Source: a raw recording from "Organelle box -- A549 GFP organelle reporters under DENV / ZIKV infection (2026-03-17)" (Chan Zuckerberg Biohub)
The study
Live A549 human lung adenocarcinoma cells, each well carrying one GFP-tagged organelle marker, were imaged in 3D every 6 h on a spinning-disk confocal, with Dengue virus, with Zika virus, or uninfected (two replicate wells).

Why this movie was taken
It is one of 8 fields filmed with the ACTB marker in the Zika well, D3, as part of a systematic collection; it was not chosen for what it shows and may be uneventful. Left: GFP-tagged ACTB, a marker for the actin cytoskeleton, as a maximum projection that may not span the cells' whole depth (gamma 0.7, fixed contrast; the brightest parts can saturate). Right: label-free phase reconstructed from brightfield, one plane. Five frames, at 0, 6, 12, 18 and 24 h after the first; filming began a few hours after virus was added, dose not given. 0.353 µm per pixel. No channel reports which cells are infected. Cells can move, divide or detach unseen between frames. No bleaching, drift or focus correction was added. Fields of one well may overlap and are not independent replicates.

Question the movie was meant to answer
In a well given Zika virus, do the actin reporter's distribution and brightness, cell shape and cell number change over 24 h, and how does this compare with the Dengue and uninfected wells?

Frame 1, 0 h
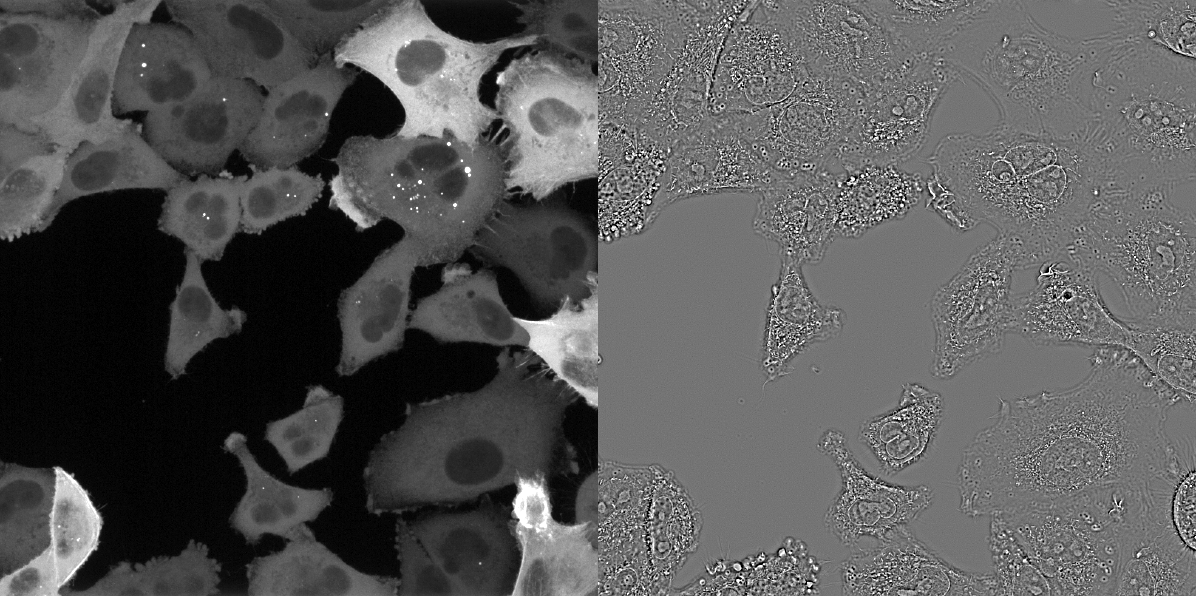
These A549 lung carcinoma cells are mostly spread and attached at subconfluent density, covering roughly two thirds of the substrate, with their actin machinery working and no obvious virus damage. Actin cycles between soluble monomers and filaments: polymerization at the margin pushes out lamellipodia and ruffles, while contractile bundles and adhesions hold cell shape. GFP-ACTB reports both pools. Most cells show a diffuse cytoplasmic haze that largely spares the nucleus, probably mostly unpolymerized actin, with filaments standing out at the edges. The large cell near the centre of the close-up borders a bright ruffle-like flap, and fine spikes, either filopodia or retraction fibres, bridge several neighbours. A few cells are compact, with knobbly margins and coarse vesicles in phase; similar ones sit in uninfected wells at 0 h, so they probably reflect handling or basal stress.

Reporter level varies widely between cells, probably from unequal expression, so brightness alone cannot mark infection. That large cell holds two large nuclear bodies and a smaller one, and many round, bright puncta. The puncta could be tagged-actin aggregates or actin in vesicles or lysosomes; uninfected cells in this experiment carry them too, so they need not be viral. Its nuclei suggest failed cytokinesis or nuclear fragmentation, both plausible in a cancer line.

In other work, Zika replicates on remodelled ER, rearranges the cytoskeleton (PMC10766649) and can cause vacuolation and death (PMC6971992), usually over a day or more. A few hours after virus addition, this is an early reference state.

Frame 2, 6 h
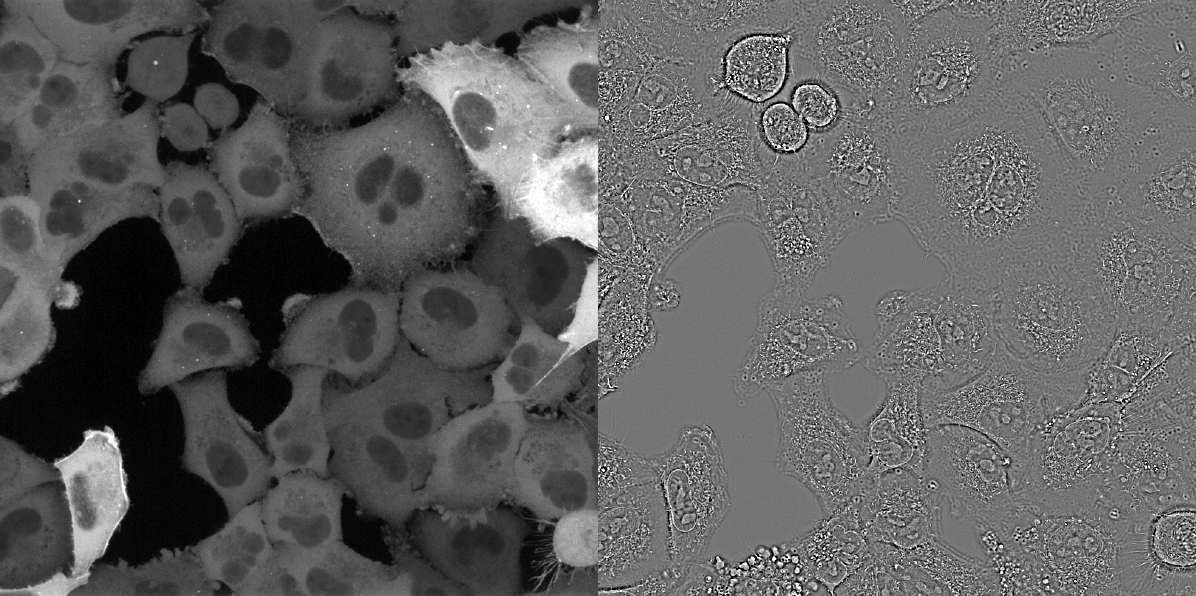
The population is still spreading and probably proliferating, with no clear viral damage. Cells have closed much of the open space and made broader contacts, which points to actin-driven protrusion and migration, with division perhaps adding cells. Near the upper left, two small, equal round neighbours look like recent daughters. The larger round cell beside them, and another at the lower right with radiating retraction fibres, fit mitotic rounding, when cortical actomyosin stiffens the cell and adhesions shrink. Early detachment or death could also round a cell, so the next frame matters.

The large cell, recognisable by its three nuclear bodies, has lost its bright marginal flap and flattened into a broader shape edged with fine spikes. Its nuclei remain intact, which argues against apoptotic fragmentation. Its large actin puncta have given way to fewer, fainter ones, possibly through dissolution or lysosomal clearance, though the projection could miss some. Nothing here separates infection from normal growth.

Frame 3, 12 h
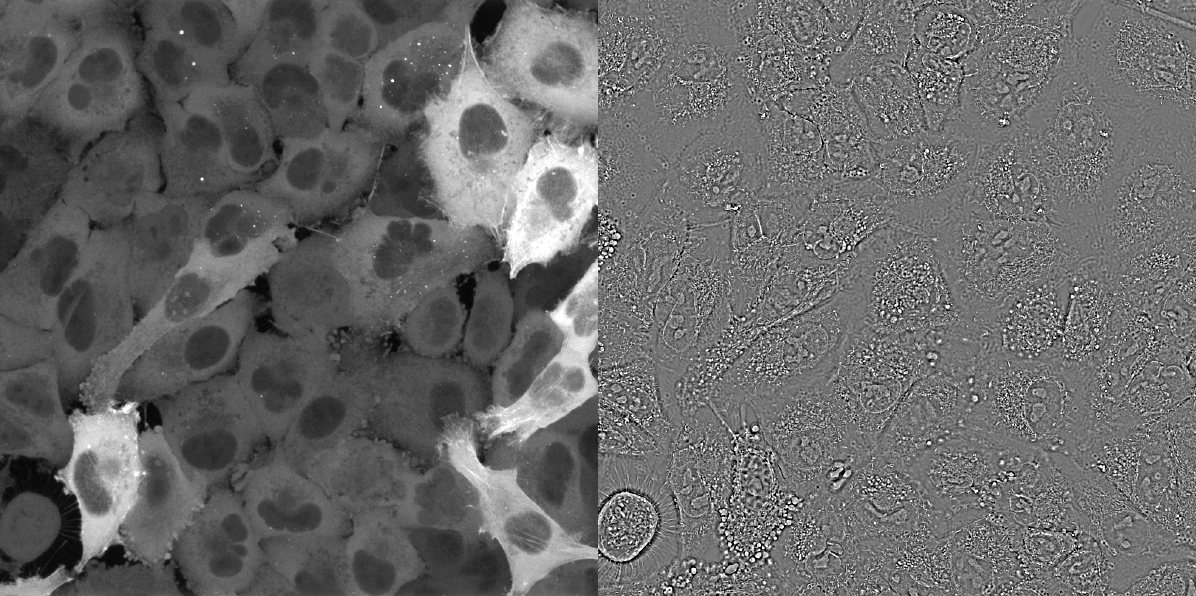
The cells have sealed most of the remaining open space into a nearly continuous sheet, now covering about 98% of the field, so actin-driven spreading and migration, probably with division, still dominate. The strongly expressing cell at lower left keeps a bright ruffle at its upper end, but now meets a long, spindle-shaped cell that has moved or stretched in, with a knobbly, ruffled or blebbed end at the contact. Other strong expressers have entered from the right edge; one carries parallel actin bundles across its nucleus, probably stress fibres.

The round cells at upper left are gone and spread cells fill their place. This favours mitosis and respreading over death, though six hours hides their fate. A new round cell at lower left is anchored by radiating retraction fibres; its GFP-ACTB fills the body without a clear nuclear shadow, which fits nuclear-envelope breakdown in mitosis.

The large cell with three separate nuclear bodies can no longer be recognised. Two cells near its former place have lobed nuclei and scattered puncta; either could be that cell reshaped, or both its daughters.

Beside the bright cell, a cell with blebs on its margin coincides with a mound of coarse vesicles in phase. This may be stress or vacuolation, but a blebbed, vesicle-laden cell lay at the nearby lower edge from 0 h, and uninfected wells have such cells, so it cannot be assigned to Zika.

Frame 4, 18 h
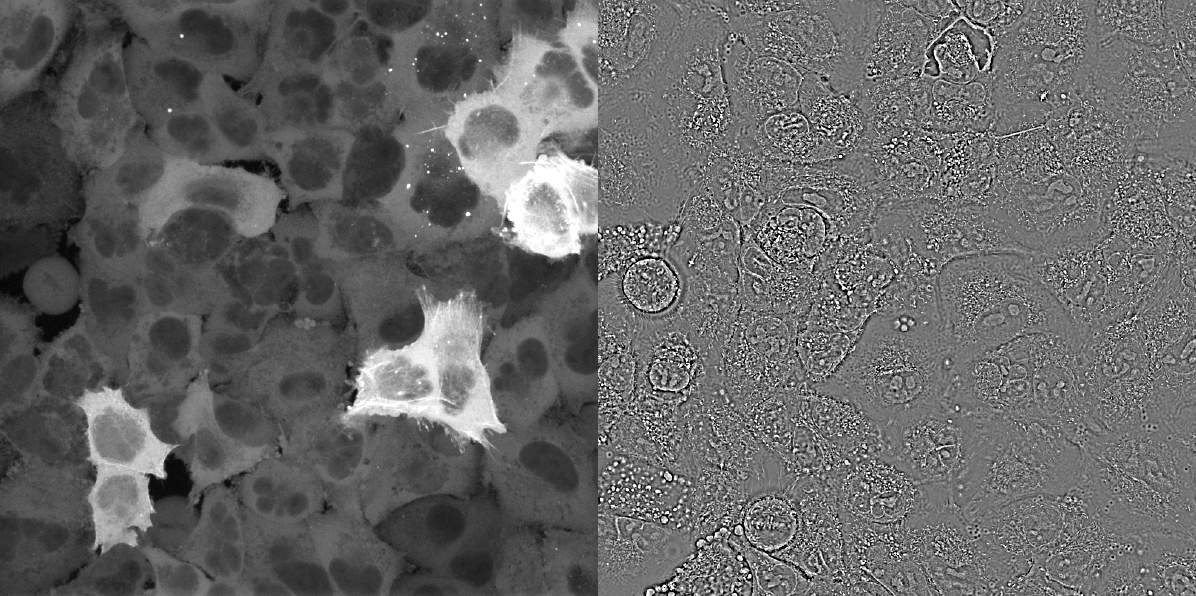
The cells hold a confluent sheet and keep moving and dividing within it, with no widespread loss that would suggest viral killing. At lower left, the single strongly expressing cell has apparently been replaced by two abutting, equally bright, single-nucleus cells. They are probably its daughters, sharing inherited GFP-ACTB. Below and beside them, a round cell in phase has what looks like a chromosome plate, fitting metaphase. A second round cell near the left edge has a bar-shaped zone that excludes GFP-ACTB, probably its chromosomes.

Two bright cells near the right edge have probably migrated inward and joined. They press along a shared border, with parallel actin bundles fanning from one end, while a thick marginal bundle and retraction fibres suggest contraction along the opposite edge.

The bright cell at upper right has compacted against a bright neighbour, with an intense, rough cortex; pre-mitotic rounding, contraction or stress could each do this. Puncta around two lobed nuclei nearby are brighter than at 12 h. If one is the earlier multinucleate cell, its puncta have re-formed, weakening the clearance idea.

Stress may be starting. Vesicle-laden cells lie along the left and lower edges, some cells have sharp, refractile borders, and coarse phase texture has risen from about 2% to 6% of the field. The uninfected fields examined stay at or below about 2%. Two mitotic cells contribute, so the rise is only suggestive.

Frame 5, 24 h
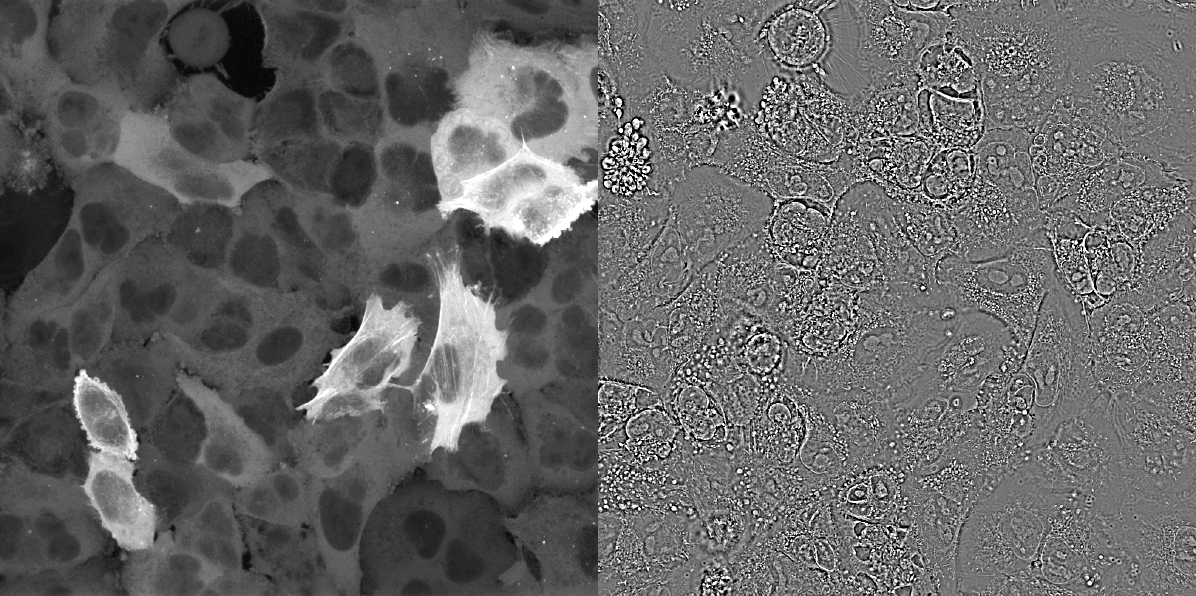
Many cells in the sheet are now rounding up, vacuolating or breaking up while most of it stays attached. In phase, clusters of compact, sharply bordered cells packed with vesicles fill much of the left half, with clear pockets around several. Blebbed granular bodies at upper left and bottom look like dying cells. Coarse texture has risen from about 6% to 18% of the field. Another Zika field reaches 8% and a Dengue field 5%, while three uninfected fields stay below 2%, including one equally confluent. Crowding alone is therefore a poor explanation, and a virus-related cytopathic change is likely, although no cell is known to be infected. The sheet itself still covers about 98% of the field.

The joined bright cells have pulled apart, leaving a thin tether. Both carry long parallel bundles, probably stress fibres; those crossing the right cell's nucleus suggest contractile tension along its length. At upper right, one strong expresser has taut edge bundles, while a cell pressed against it keeps a rough, punctate cortex and blebbed margin, so the compacted cell may not have recovered. Their neighbour contains round, actin-outlined compartments, possibly macropinosomes or vacuoles. Zika can cause vacuolation in other work (PMC6971992).

The lower-left pair remains together, consistent with daughters. The earlier round cells are no longer round, and a new one at the top sits in a gap with retraction fibres, fitting continued mitosis. The puncta near the lobed nuclei are mostly gone, suggesting turnover or movement out of view.

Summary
These A549 cells use actin to spread, adhere, contract and round for division, and GFP-ACTB reports both soluble and filamentous pools. At 0 h the cells were subconfluent, with ruffles, fine marginal spikes and much open substrate. By 6 h they had spread into broader contacts, and by 12 h they formed a nearly continuous sheet, through spreading, migration and probably division. Round, loosely anchored cells appeared in every frame, and one held a plate-like chromosome array at 18 h, so division probably continued throughout. A strongly expressing cell at lower left was apparently replaced by two similar cells by 18 h, still paired at 24 h. Two other bright cells pressed together at 18 h, then separated by 24 h, leaving a thin tether and carrying long parallel bundles, probably contractile stress fibres. From 18 to 24 h many cells became compact, sharply bordered and vesicle-filled, and several blebbed bodies looked like dying cells, but the sheet did not collapse.

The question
The movie answers partly, helped by one more Zika field, one Dengue field and three uninfected fields. Cell cover rose from about 64% to 98% by 12 h and held; cells counted by eye went from roughly 32 to 65, levelling off after 18 h. An uninfected field roughly doubled too. The typical reporter level stayed within about 12% of its starting value, as in most other fields, so no population-wide actin shift appeared. Ruffles and puncta came and went, and bundles were prominent in a few bright cells from 12 h. Cell texture and shape differed most: coarse, refractile phase texture reached 18% of this field at 24 h, 8% in the other Zika field and 5% in Dengue, against below 2% in uninfected fields. This fits virus-related stress, strongest in Zika. With no infection marker, unknown dose, one well per virus and non-independent fields, cause is not proven.

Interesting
1. Lobed or multiple nuclei recur from 0 to 24 h. Failed cytokinesis or nuclear deformation could produce them; in other work, Zika replication compartments gather beside the nucleus (PMC10754076) and might dent it. Their presence at 0 h and in uninfected wells favours a pre-existing trait. I am confident of the shapes, not the cause. Blind counts across wells, with DNA, lamin and viral-antigen staining, would test this.

2. A brighter cell curves around a round neighbour's nucleus at 18 h, and rounded cells with sharp phase borders, some in clear pockets, fill parts of the sheet at 24 h. This could be virus-induced rounding and vacuolation, overlap from crowding, or cell-in-cell entry (entosis). The equally confluent uninfected field lacks them, which favours the first with moderate confidence; confidence in entosis is low. Viral-antigen staining with membrane, ER and lysosome labels, full z-stacks and ROCK inhibition would discriminate.

3. Prominent bundles and ruffles occur mainly in strong expressers. Excess tagged actin might alter actin assembly, or brightness may simply make filaments easier to see. Faint bundles also show in dimmer cells of the uninfected and Dengue wells, so I favour visibility, with moderate confidence. Phalloidin staining and traction measurements across expression levels would test it.

